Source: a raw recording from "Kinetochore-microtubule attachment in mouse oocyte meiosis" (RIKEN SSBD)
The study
The authors ask how the stability of kinetochore-microtubule attachments is regulated in space and time during meiosis I in mouse oocytes, and what Aurora B/C kinases, phosphatase and bivalent stretching contribute.

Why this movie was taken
It is one of a set of live oocyte recordings made for an experiment with AZD1152, an Aurora B/C inhibitor. The archive says the drug was added 3 h after nuclear envelope breakdown, but the frame of addition is not recorded and the set may include untreated controls, so it is unsure whether this file contains any treated period. It is one of two recordings in the session, probably consecutive parts; the stage at the first frame is not recorded. Left panel: confocal maximum projection of 17 planes 1.5 µm apart; green is mEGFP-CENP-C (kinetochores), magenta is H2B-mCherry (chromosomes). Depth is lost, so objects may overlap. Right panel: transmitted light, middle plane. 40 frames, about 5.07 min apart, 0 to 197.6 min; 9 are missing and black. Field 30 µm, 0.119 µm per pixel. Contrast is fixed per channel, images are smoothed and bleaching is uncorrected. Jumps of the whole field are probably microscope re-centring. Microtubules are not labelled.

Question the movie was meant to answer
How do the kinetochores and chromosomes of this oocyte change in position and arrangement over time, and, if the inhibitor is present, does their behaviour change?

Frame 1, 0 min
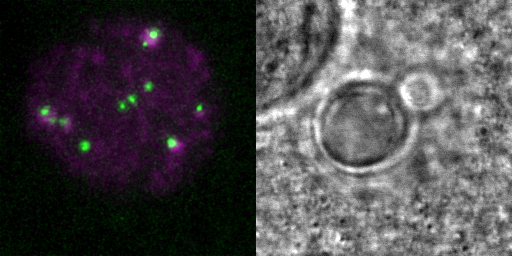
The system is a mouse oocyte about to enter meiosis I. Its 20 bivalents, each a pair of homologous chromosomes joined by crossovers, should carry 40 functional kinetochores, because the two sister kinetochores of each homolog act as one. Normally the nuclear envelope breaks down and a spindle assembles without centrioles. The kinetochores then gradually gain stable microtubule attachments that stretch the bivalents between the poles. Aurora B/C destabilises attachments, phosphatase opposes it, and stretching is thought to shift the balance. The inhibitor asks what happens when that destabilising activity is lost.

Here the oocyte still appears to be in prophase arrest. H2B fills a rounded nucleus about 22 µm across, much of it as faint, uncondensed chromatin, and the large smooth body in transmitted light is probably the nucleolus, with a smaller one beside it. CENP-C marks only about ten foci of unequal size, too few for separate kinetochores. Centromeres are therefore probably clustered, and several foci sit on dense H2B patches that are likely chromocentres; overlap in projection may hide others. With the nucleus apparently intact, kinetochores should not yet meet spindle microtubules, and under the archived schedule no inhibitor would be present yet.

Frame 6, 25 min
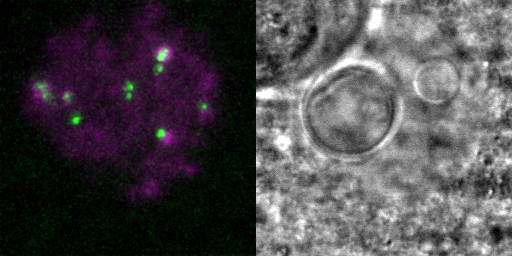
The oocyte is probably nearing nuclear envelope breakdown, though breakdown itself is not evident. The H2B-filled nucleus loses its rounded outline, most clearly by 20-25 min, when it has an indentation on one side and a chromatin lobe on the opposite side. This probably reflects a folding envelope, which precedes breakdown in other mouse oocytes, or chromatin drawing unevenly toward the periphery; a tilting nucleus could add to it. The large nucleolus is still sharply bounded and much of the H2B remains diffuse, so chromosome condensation has not clearly advanced.

CENP-C still marks only about ten foci or clusters, so the centromeres have not resolved into separate kinetochores. They are nevertheless mobile: the central pair turns relative to its neighbours, and a lone focus ends beside the large chromocentre cluster. The smaller nucleolus-like body also moves away from the large nucleolus, from touching to about 10 µm between centres. These movements suggest stirring inside the nucleus rather than spindle-driven movement.

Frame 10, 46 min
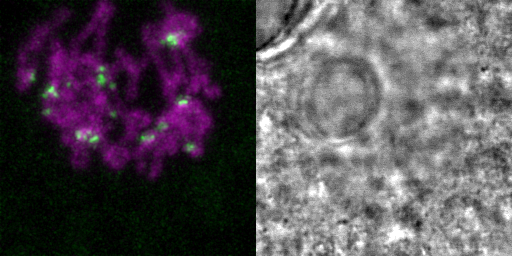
The oocyte is entering meiosis I, with nuclear envelope breakdown most likely between 41 and 46 min. The clearest sign is that the nucleus loses its soluble CENP-C: the faint nucleoplasmic signal, about 1.4 times the cytoplasmic level at 41 min, falls to about 0.7 of it by 46 min, as expected if the envelope has become leaky. A faint curved border in transmitted light disappears over the same interval. The smaller nucleolus-like body fades and then vanishes, while the large nucleolus shrinks from about 10 to 8.5 µm and loses its sharp edge. Focus may contribute, but CDK1-driven nucleolar disassembly fits.

Chromatin meanwhile condenses: diffuse H2B gives way to brighter, thread-like masses, presumably as condensin compacts the bivalents. CENP-C clusters loosen into perhaps twenty foci, some closely paired, as centromeres separate from shared chromocentres; many still overlap. Bivalents remain scattered over about 24 µm, with no alignment or stretching that would indicate stable attachments.

If breakdown is correctly timed, the scheduled drug addition would fall near 221-226 min, after this recording ends.

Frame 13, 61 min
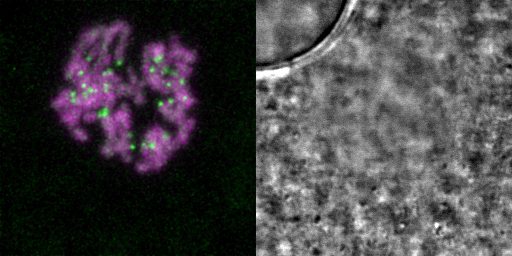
The oocyte has now clearly left prophase, and its chromosomes have condensed and gathered. The large nucleolus has vanished in transmitted light, supporting breakdown by about 46 min. H2B resolves into sharper threads and rods with gaps between them, and the whole chromosome mass contracts from about 24 to 17 µm across. Condensin-driven compaction plus loss of the envelope's support could explain this. In other mouse oocytes, microtubules also start to gather around chromosomes at this stage, but they are unlabelled here.

CENP-C clusters have largely dispersed into roughly 25-30 foci, as shared chromocentres come apart. Some foci sit at the ends of threads, as expected for telocentric mouse chromosomes. CENP-C also now coats the chromosome arms, its signal there rising about fourfold since 46 min while H2B brightens by only about a third. H2B-mCherry bleed-through therefore cannot explain it; a cytoplasmic pool probably gained access to chromatin once the envelope was open.

Kinetochores remain scattered, with no ring, plate or consistently stretched bivalents, so nothing yet points to stable attachments.

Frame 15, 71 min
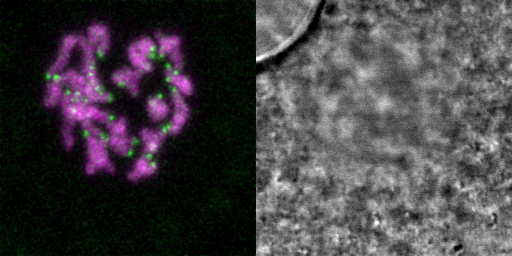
The bivalents have now become distinct bodies and are turning their centromeric ends inward, the first shared orientation in this oocyte. Condensation continues: the fuzzy H2B threads thicken into smooth rods, loops and forked shapes separated by clear gaps. The chromosome mass no longer contracts, staying about 17-18 µm across, so compaction now acts within bivalents more than on the whole group.

Between 61 and 71 min, many CENP-C foci, now roughly 30-35, come to line the inner side of the chromosome group around a largely chromatin-free centre, while many arms point outward. Some foci remain over chromatin or at the outer edge, and projection could exaggerate the pattern. In other mouse oocytes, chromosomes take this arrangement on a central microtubule ball, with motors probably pushing the arms outward. That is a likely cause here, although microtubules are unlabelled.

Several forked bivalents have closely spaced foci at the inner end, so homologous kinetochores may face the same way. I see no plate or consistent stretching, and so no sign of stable bi-orientation.

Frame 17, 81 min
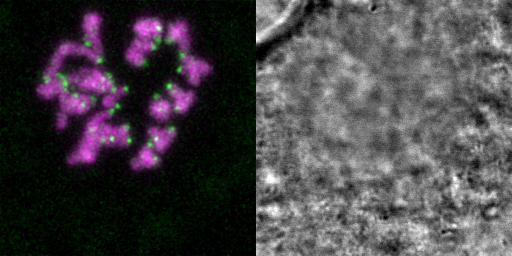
The bivalents are moving outward, away from a shared centre that is becoming clearer of chromatin. The chromosome group widens steadily from about 17.5 to 20.5 µm along one axis but stays about 18.5 µm along the other. A bivalent lying over the centre at 71 min has moved to the rim by 76 min, and the gap now opens through one side of the group. In other mouse oocytes, growth of the microtubule ball and motors pushing on chromosome arms spread chromosomes this way. Both probably act here, though a change in tilt could alter the projected width.

Many CENP-C foci still line the gap with chromatin outside them, so the inward orientation persists, most clearly on the less crowded side. Condensation also continues, as several rods become shorter and stubbier.

The two apparent groups are not separating homologs: kinetochore pairs remain on single bivalents, without consistent stretching between them. This looks like an early, incomplete ring rather than bi-orientation.

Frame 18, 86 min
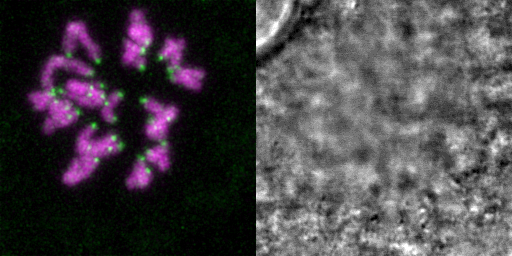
The bivalents are still spreading outward, now along the axis that lagged before: the chromosome group lengthens from about 18.5 to 21 µm there while the other axis stays near 20.5 µm. Expansion in both directions makes tilt alone a weaker explanation and fits outward pushing by a growing microtubule ball, although the microtubules remain unseen.

The bivalents also rotate and show their shapes more clearly. One outer bivalent opens into a V, with CENP-C at both tips facing inward and about 3.5 µm apart, so its homologs probably remain joined distally while their kinetochores face the same side. Movement is not uniformly outward, however: a bivalent on the less crowded side pushes a CENP-C-tipped arm into the central gap, and a small bivalent stays at the gap's inner edge. Transient, unequal microtubule contacts could produce such independent motion.

Wider spacing between paired foci is not yet evidence of bi-orientation: rotation or opening can explain it, and the bivalents share no stretching axis.

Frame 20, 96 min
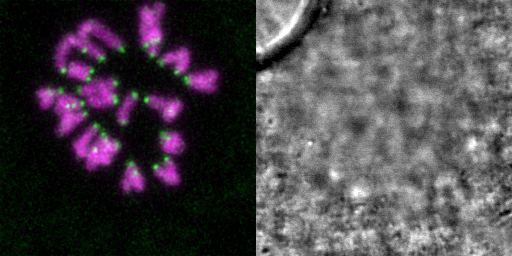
The bivalents complete a more continuous ring, and outward spreading slows. This matches the prometaphase belt of mouse oocytes, in which chromosomes travel over a still spherical spindle to the rim of its future equator (PMC12457643). The open centre suggests that the belt is seen nearly along the future spindle axis, so pulls toward the poles could lie largely in the hidden depth. The group reaches about 21-22 µm across by 91 min and then barely changes, but between 91 and 96 min it turns as a unit by about 6°. Neighbours also separate: the large mass on the less crowded side resolves into a stalked and a rounded bivalent. Compaction and local pushing on the arms probably both contribute. Most CENP-C foci still face the chromatin-poor centre.

The small bivalent beside the central gap behaves differently. It straightens from a bent form into a rod with CENP-C at opposite ends, and their spacing grows from about 2.9 to 3.5 µm. This could be the first kinetochore pair pulled in opposite directions, though rotation into the image plane would look similar. One bivalent does not show stable bi-orientation, and the V-shaped bivalents still point both kinetochores inward.

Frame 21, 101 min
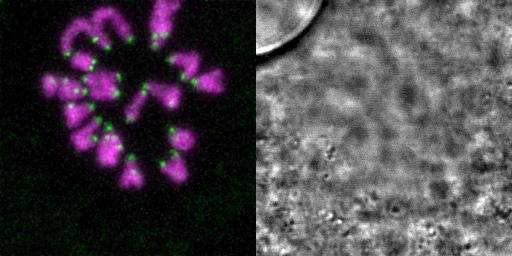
The bivalents are still separating into individual bodies around the ring, which also turns slightly further, by about 3° in the same sense as at 96 min, while two inner ones approach each other. On the crowded side, fused-looking chromatin masses resolve into a stubby rod, a wedge and a narrower body with clear gaps between them. The two arched bivalents move outward by about 1 µm relative to the group. The ring's width stays near 21.5 µm, so spreading is now local rather than general; one bivalent partly leaves the field, hiding the full length. Microtubule pushing on individual arms probably drives this. Most CENP-C foci still face the centre, including both tips of each arch.

The small inner bivalent swings toward the stalked one, bringing their nearest kinetochores from about 1.5 to 0.8 µm apart. They may be drawn along the same microtubule bundle, though they could lie at different depths. Its own kinetochores are about 3.4 µm apart, little changed, so the possible bi-orientation raised at 96 min gains no clear support.

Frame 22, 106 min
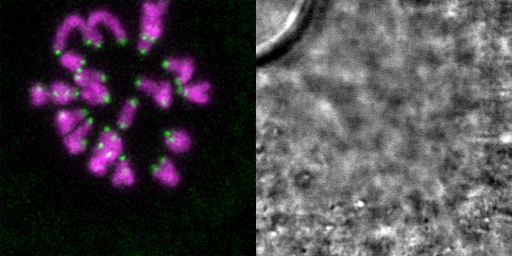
The bivalents are still repositioning individually while the ring holds its size, about 21.5 µm across, so pushing and pulling now seem roughly balanced. The contact between the two inner bivalents has not lasted: their nearest kinetochores separate from about 0.8 to 2.5 µm, which weakens the shared-bundle idea at 101 min. The small bivalent's own CENP-C foci draw only slightly closer, from about 3.4 to 3.0 µm. A slight tilt in depth or a drop in opposing pull could explain so small a change, and it does not support growing tension.

On the crowded side, a blocky chromatin mass begins to split, and a large oval mass carrying four foci lengthens from about 4 to 5 µm. Each is probably two overlapping bivalents sliding apart rather than one being stretched. Meanwhile, the neighbouring wedge and narrow body draw closer. Most kinetochores still face the centre, consistent with transient contacts that Aurora B/C would be expected to destabilise, though its activity is not measured here.

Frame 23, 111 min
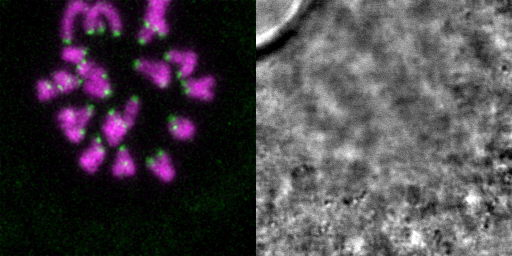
The bivalents keep shifting individually within a ring that stays about 21 µm wide, so the system still looks like local pushing and pulling without alignment. The large oval mass separates into two bodies whose centres are about 4.5 µm apart. The outer one has CENP-C near its inner tip, supporting the earlier reading of two overlapping bivalents rather than one being stretched.

Other contacts form or persist. The small inner bivalent now overlaps the upper body released by that split, with its own kinetochores still about 3 µm apart if the overlapped focus belongs to it. The wedge and narrow body lose the gap between them, and the cleft in the blocky mass closes, so the split suggested at 106 min was not sustained and may have reflected overlap or tilt.

The arched bivalents narrow: their outermost kinetochores draw from about 7.7 to 5.9 µm apart, still facing inward. Drift toward each other or rotation could explain this. It does not resemble homologous kinetochores being pulled to opposite poles, and no shared stretching axis has appeared.

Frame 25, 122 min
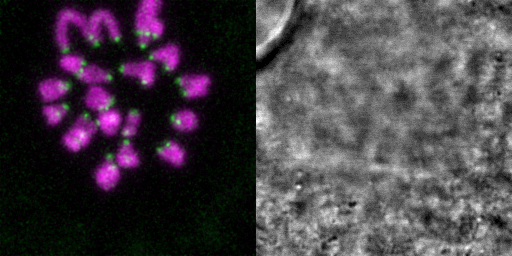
The bivalents are now being carried around the ring together while still shifting individually. Since 111 min the group as a whole has turned by about 7°, opposite to the earlier turn at 91-101 min, and opposite sides move in opposite directions, so stage drift cannot explain it. The microtubule ball beneath them may be turning, though whole-oocyte rotation or a change in tilt could contribute. The ring stays about 20-22 µm across and most kinetochores still face its centre.

Overlapping masses also come apart, leaving about 18 distinguishable bodies, close to the expected 20. One oval mass resolves into a rounded bivalent and a rod with CENP-C at opposite ends, about 3.4 µm apart. The rod could be under opposing pulls, but it lies side-on, so its spacing alone cannot show this. The small inner bivalent moves clear of its neighbour, and its foci are only about 2.5 µm apart. The stalked bivalent's foci also close from about 4 to 3 µm. Within the image plane no stretching lasts, which fits transient attachments, although bivalents tilting toward the viewer would shorten in the same way.

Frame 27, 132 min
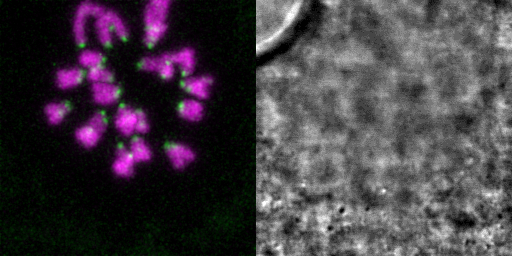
The bivalents are still being moved individually, and the coherent turning of the ring seen at 122 min does not clearly continue. After the movement shared by the whole field is discounted, neighbours shift in mixed directions: two bivalents on the crowded side spread from about 3 to 4.3 µm between centres, while two opposite them close from about 4.2 to 2.8 µm. The ring stays near 20 µm wide and most CENP-C foci still face its centre. The CENP-C coat on the arms has meanwhile faded to less than half its 61 min level while the kinetochore foci keep their brightness, so an arm-bound pool is probably being lost rather than bleached.

The rod that might have been under opposing pulls keeps its kinetochores about 3.4 µm apart until 127 min. By 132 min it looks shorter, with foci only about 2.3 µm apart, though it now lies close against its neighbours. The small inner bivalent overlaps the rounded one by 127 min, and its foci draw to roughly 2 µm. Tilting or lost attachments could explain both, so neither supports sustained stretching, but depth is hidden and their attachment state stays unresolved.

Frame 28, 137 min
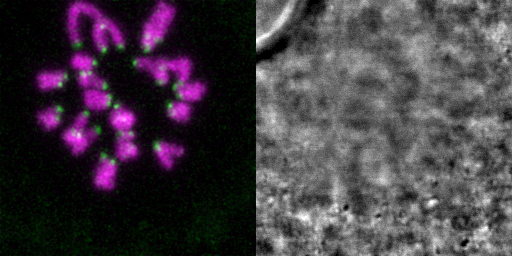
The bivalents continue to move independently, and two are pushed further outward while their kinetochores still face the ring's centre. After the shared drift is discounted, the lowest bivalent parts from its overlapping neighbour, with centres going from about 2.3 to 4 µm apart, and another on the crowded side moves out by about 1 µm. Motors pushing on the arms probably drive this. Overall ring width stays near 20 µm.

The most informative change is in a bivalent beside the crowded rim. Its neighbouring CENP-C foci spread from about 0.9 to 2.4 µm as two chromatin arms open into a V. Both tips still point inward, so unequal pulling from the same side, or rotation, explains this better than opposing poles. A second bivalent may overlap its base.

The side-on rod's foci also return to roughly 2.5 µm apart, so its shortening at 132 min was reversible, fitting tilt or changing load. The small inner bivalent is no longer clearly separable. No shared stretching axis has appeared.

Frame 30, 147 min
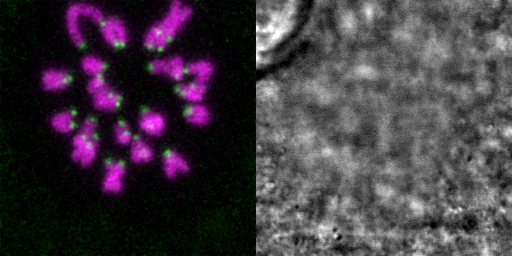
The bivalents keep turning and changing neighbours, and several opened shapes now close again. The V beside the arch appears to close steadily, its kinetochores drawing from about 1.9 to 1.2 to 0.6 µm apart until two foci sit side by side at the inner tip of an oval body. The arch and V overlapped at 137 min, so which focus belongs to which is not certain. The V highlighted on the crowded side also narrows, its foci going from about 2.4 to 1.9 µm. Rotation could contribute, but in neither case do the kinetochores move toward opposite poles within the image plane.

The rounded bivalent moves about 2.4 µm toward the less crowded side after shared drift is discounted, its visible CENP-C focus still toward the centre. A small bivalent, probably the inner one lost by 137 min, emerges beside it with foci about 1.4 µm apart. Opposite, a continuous mass splits into stalked and bent bivalents. Local microtubule pulls and arm pushing probably cause this. The ring remains about 20 µm wide, without a shared stretching axis.

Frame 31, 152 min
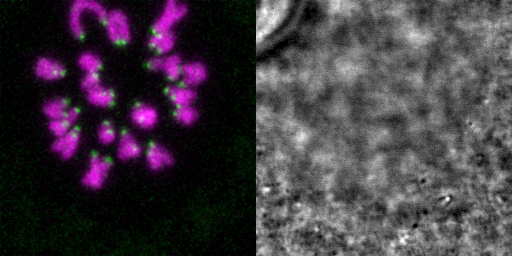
The chromosome group is being turned as a unit again, this time in the opposite sense to 122 min, while the bivalents keep adjusting locally. After shared drift is discounted, bivalents on opposite sides move about 1 µm in opposite directions around the ring, roughly 6° in 5 min, which drift cannot produce. The surrounding cytoplasm in transmitted light shifts without turning by a comparable amount, so rotation of the underlying microtubule ball is more likely than rotation of the whole oocyte. The reversal suggests back-and-forth rocking rather than steady rotation. The rounded bivalent, closer to the centre, moves less, so the small inner one draws away from it, from about 3.7 to 4.9 µm between centres.

Two compound masses also open. One resolves into neighbouring bivalents whose CENP-C pairs stay about 2.1 and 0.9-1.3 µm apart, so overlap is being relieved without visible stretching. Opposite, the "bent bivalent" at 147 min divides into two rounded bodies and was probably two overlapping bivalents.

The small bivalent's foci remain only 1-1.4 µm apart, the ring stays about 20 µm wide and most kinetochores face inward, so no shared bi-orientation is evident.

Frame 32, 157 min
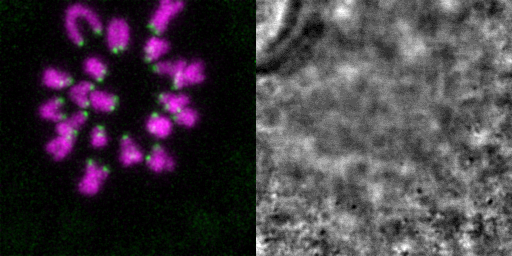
The bivalents are being pushed apart individually, and the group's turning at 152 min has not clearly continued: after shared drift is discounted, neighbours move in mixed directions. The rounded bivalent travels furthest, leaving the interior for the ring at roughly 2 µm in 5 min, so its distance from the small inner bivalent grows from about 4.8 to 7.2 µm. Its visible CENP-C focus still faces away from the rim, as expected if motors push its arms outward, though a pull by unseen microtubules could also move it.

Two compound masses come apart, one beside the field edge and one on the less crowded side. The body freed from the latter shows both foci on its inner side, about 2 µm apart. I now count about 20 bodies, some still touching, matching the expected intact bivalents.

The arch narrows, its kinetochores closing from about 3.3 to 2.5 µm. With the ring still near 20 µm wide and no shared stretching axis, stable bi-orientation remains unsupported.

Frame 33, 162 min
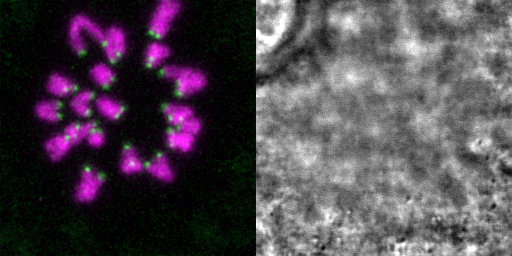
One interior bivalent is driven to the rim while others stay inside the ring, so the chromatin-free centre widens only on the less crowded side. After shared drift is discounted, the rounded bivalent keeps travelling outward, about 2.5 µm in 5 min, until it abuts its neighbours on the less crowded rim, some 8.5 µm from the ring's centre. It also turns as it arrives: a CENP-C focus that pointed along the ring now lies on the inner side. Arms pushed outward while kinetochores stay near the microtubule ball would produce this, though the microtubules remain unseen. On the crowded side, at least two bivalents still lie within about 4 µm of the centre.

The small inner bivalent moves the opposite way, about 1 µm, to touch the rod on the crowded side, so the two are now about 10 µm apart instead of 7.2. Its foci sit side by side, roughly 0.6 µm apart. This shows no stretching in the image plane, but a bivalent pulled along the line of sight would look much the same.

The arch's kinetochores part slightly, from about 2.5 to 2.7 µm, so its earlier narrowing did not continue. The ring remains about 20 µm wide, with no shared stretching axis.

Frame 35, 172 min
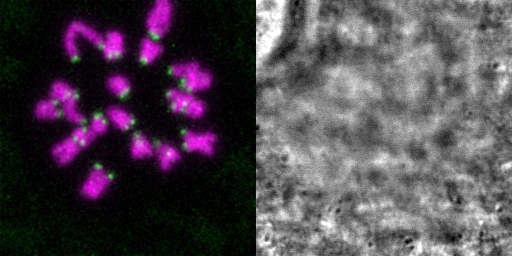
The bivalents are turning together again while several move inward, so the ring's centre becomes more occupied. After shared drift is discounted, opposite sides of the group shift in opposite directions around the ring, by roughly 5° over 10 min, in the same sense as at 122 min and opposite to 152 min. The microtubule ball may be rocking; the surrounding cytoplasm also appears to turn this time, so rotation of the whole oocyte is possible.

One bivalent from the crowded side moves from about 4 to 2 µm from the centre, with CENP-C on its leading end, and two neighbours at the end opposite the arch move inward by about 1-2 µm. Unseen microtubules may be pulling on the kinetochores, or outward pushing on the arms may have weakened. In other mouse oocytes, bivalents that move to the inner part of the spindle equator stretch earlier than those left outside (PMC12457643), but no stretching is visible here. On the less crowded side, one compound mass instead opens, freeing a bivalent with both foci on its inner side, about 1.7 µm apart.

The small bivalent keeps its foci at one end, about 1 µm apart. The arch's kinetochores part from about 2.7 to 3.4 µm, but still face inward, so this is not evidence of bi-orientation.

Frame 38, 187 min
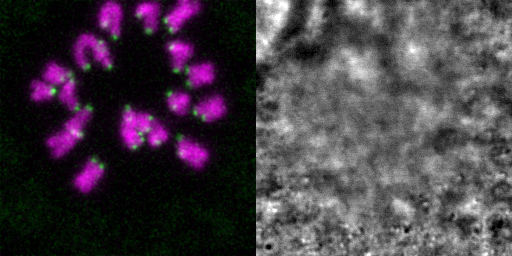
The bivalents that had moved into the interior are drawn to the end of the ring opposite the arch, clearing a broad centre, so the inward excursion at 172 min was temporary. Two interior bivalents travel with CENP-C leading. By 177 min, one has its kinetochores within about 0.5 µm of those of a neighbour, down from 1.5 µm. By 187 min they, or bivalents replacing them, form a compact group of probably three or four about 5 µm from the centre, with foci facing several directions. Pulling on shared microtubules could gather them, but overlap at different depths on the microtubule ball would look similar, and the missing frame leaves identities uncertain.

Meanwhile the less crowded rim spreads outward: its compound masses give way to four distinct bodies, and the ring widens from about 21 to 23 µm, consistent with renewed arm pushing. Most rim kinetochores still face inward. On the crowded rim, a rod keeps CENP-C at opposite ends, about 3.5 µm apart at both 177 and 187 min, a possible case of opposing pulls that has lasted. The arch's closest-fitting tips narrow from about 3.5 to 2.6 µm, and no clear shared stretching axis has emerged.

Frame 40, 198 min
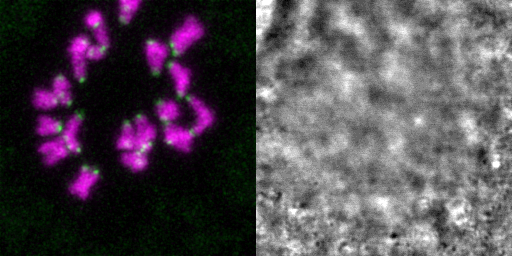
Several bivalents on both sides of the ring now look elongated between their kinetochores, the strongest hint so far of opposing pulls. On the less crowded rim, two rods and a curved bivalent carry CENP-C at opposite ends, about 3.5-3.9 µm apart, where pairs were about 1-3 µm apart at 187 min. On the crowded side, two further rods have foci about 3.9 and 4.4 µm apart, though overlap could affect them. The five axes are roughly parallel, perhaps as unseen microtubules begin to organise along a common direction. However, they also run along the rim, and the ring narrows only from about 23 to 21 µm and stays open rather than flattening into a plate. Rotation into the image plane therefore remains possible, and the missing frame makes matching uncertain.

Other bivalents still hold both foci side by side, facing inward, and kinetochore pairs across the whole group share no common axis, so general bi-orientation is not shown. The compact interior group persists, with several foci now lined up between its bodies. The arch is no longer recognisable.

By the estimated breakdown time, the recording ends about 2.5 h into meiosis I, before scheduled drug addition. These movements therefore probably show untreated attachment behaviour, not an inhibitor response.

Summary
A mouse oocyte must turn 20 scattered bivalents into stretched, bi-oriented pairs as an acentrosomal spindle assembles. At 0 min this oocyte was in prophase, with CENP-C in about ten clustered foci and H2B filling an apparently intact nucleus. Nuclear envelope breakdown probably came at 41-46 min, when the nucleus lost its soluble CENP-C, nucleolar structures faded, chromatin condensed and centromere clusters dispersed. By 61 min the chromosome mass had contracted to about 17 µm and CENP-C also coated the arms. That coat then faded steadily while the kinetochore foci kept their brightness, so it was probably an arm-bound pool being lost rather than bleaching. By 71 min many kinetochores faced a shared centre with arms pointing outward. The bivalents then spread into a ring about 21-22 µm wide by 91-96 min. This matches the prometaphase belt, formed in other mouse oocytes as chromosomes move over a spherical spindle to its future equator (PMC12457643), although microtubules were unlabelled here.

From then until about 187 min the ring roughly held its size (20-23 µm) while bivalents turned, touched, separated and made temporary inward excursions. Gaps between paired kinetochores widened and narrowed reversibly, which fits transient attachments but also tilting in the hidden depth. At 198 min about five bivalents, on both sides of the ring, looked elongated along similar directions, a possible start of opposing pulls.

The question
The movie partly answers it. Kinetochores went from clustered (0-25 min) to dispersed (46-61 min), then to an inward-facing arrangement (71-81 min) and a ring whose bivalents kept rearranging individually (96-187 min). No metaphase plate was recognisable, and no shared, sustained stretching appeared in the image plane. The ring is probably seen nearly along the future spindle axis, so stretching toward the poles could be partly hidden, and closely spaced kinetochores do not rule out bi-orientation. The 198 min frame gives only a hint of opposing pulls, because rotation could look the same and the preceding frame is missing.

It does not answer the inhibitor part. If breakdown is correctly timed, scheduled addition falls near 221-226 min, after the recording ends, and no abrupt change marks a treatment. Attachment stability itself is inferred, since microtubules are unlabelled.

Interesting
1. Arched and V-shaped bivalents kept both kinetochores facing the centre while they opened and closed (86-147 min). Homologous kinetochores may contact the same side of the microtubule ball before bi-orienting. I am moderately sure of the geometry in projection, less of the cause, because kinetochores at different depths would look side by side. Three-dimensional tracking with labelled microtubules, with and without nocodazole, would test it.

2. The ring turned as a unit by about 5-7° at a time, reversing direction: one way at 91-101 min, back by 122 min, forward again at 152 min and back by 172 min. The microtubule ball may rock, perhaps driven by motors or cytoplasmic flow. The turning is clear; confidence in the cause is low to moderate. The surrounding cytoplasm did not turn with the chromosomes at 96 or 152 min, but may have by 172 min, so whole-oocyte rotation could explain some of it. Tracking spindle and cytoplasmic markers together, then inhibiting motors or actin, would separate these.

3. Before breakdown, CENP-C clusters and the smaller nucleolus-like body moved within the nucleus (0-25 min). Cytoskeletal forces transmitted through the envelope could stir the contents. The movement is clear, but the cause is a guess and nuclear tilt may contribute. Fast volume imaging of an envelope marker, with actin or microtubules depolymerised, would test it.

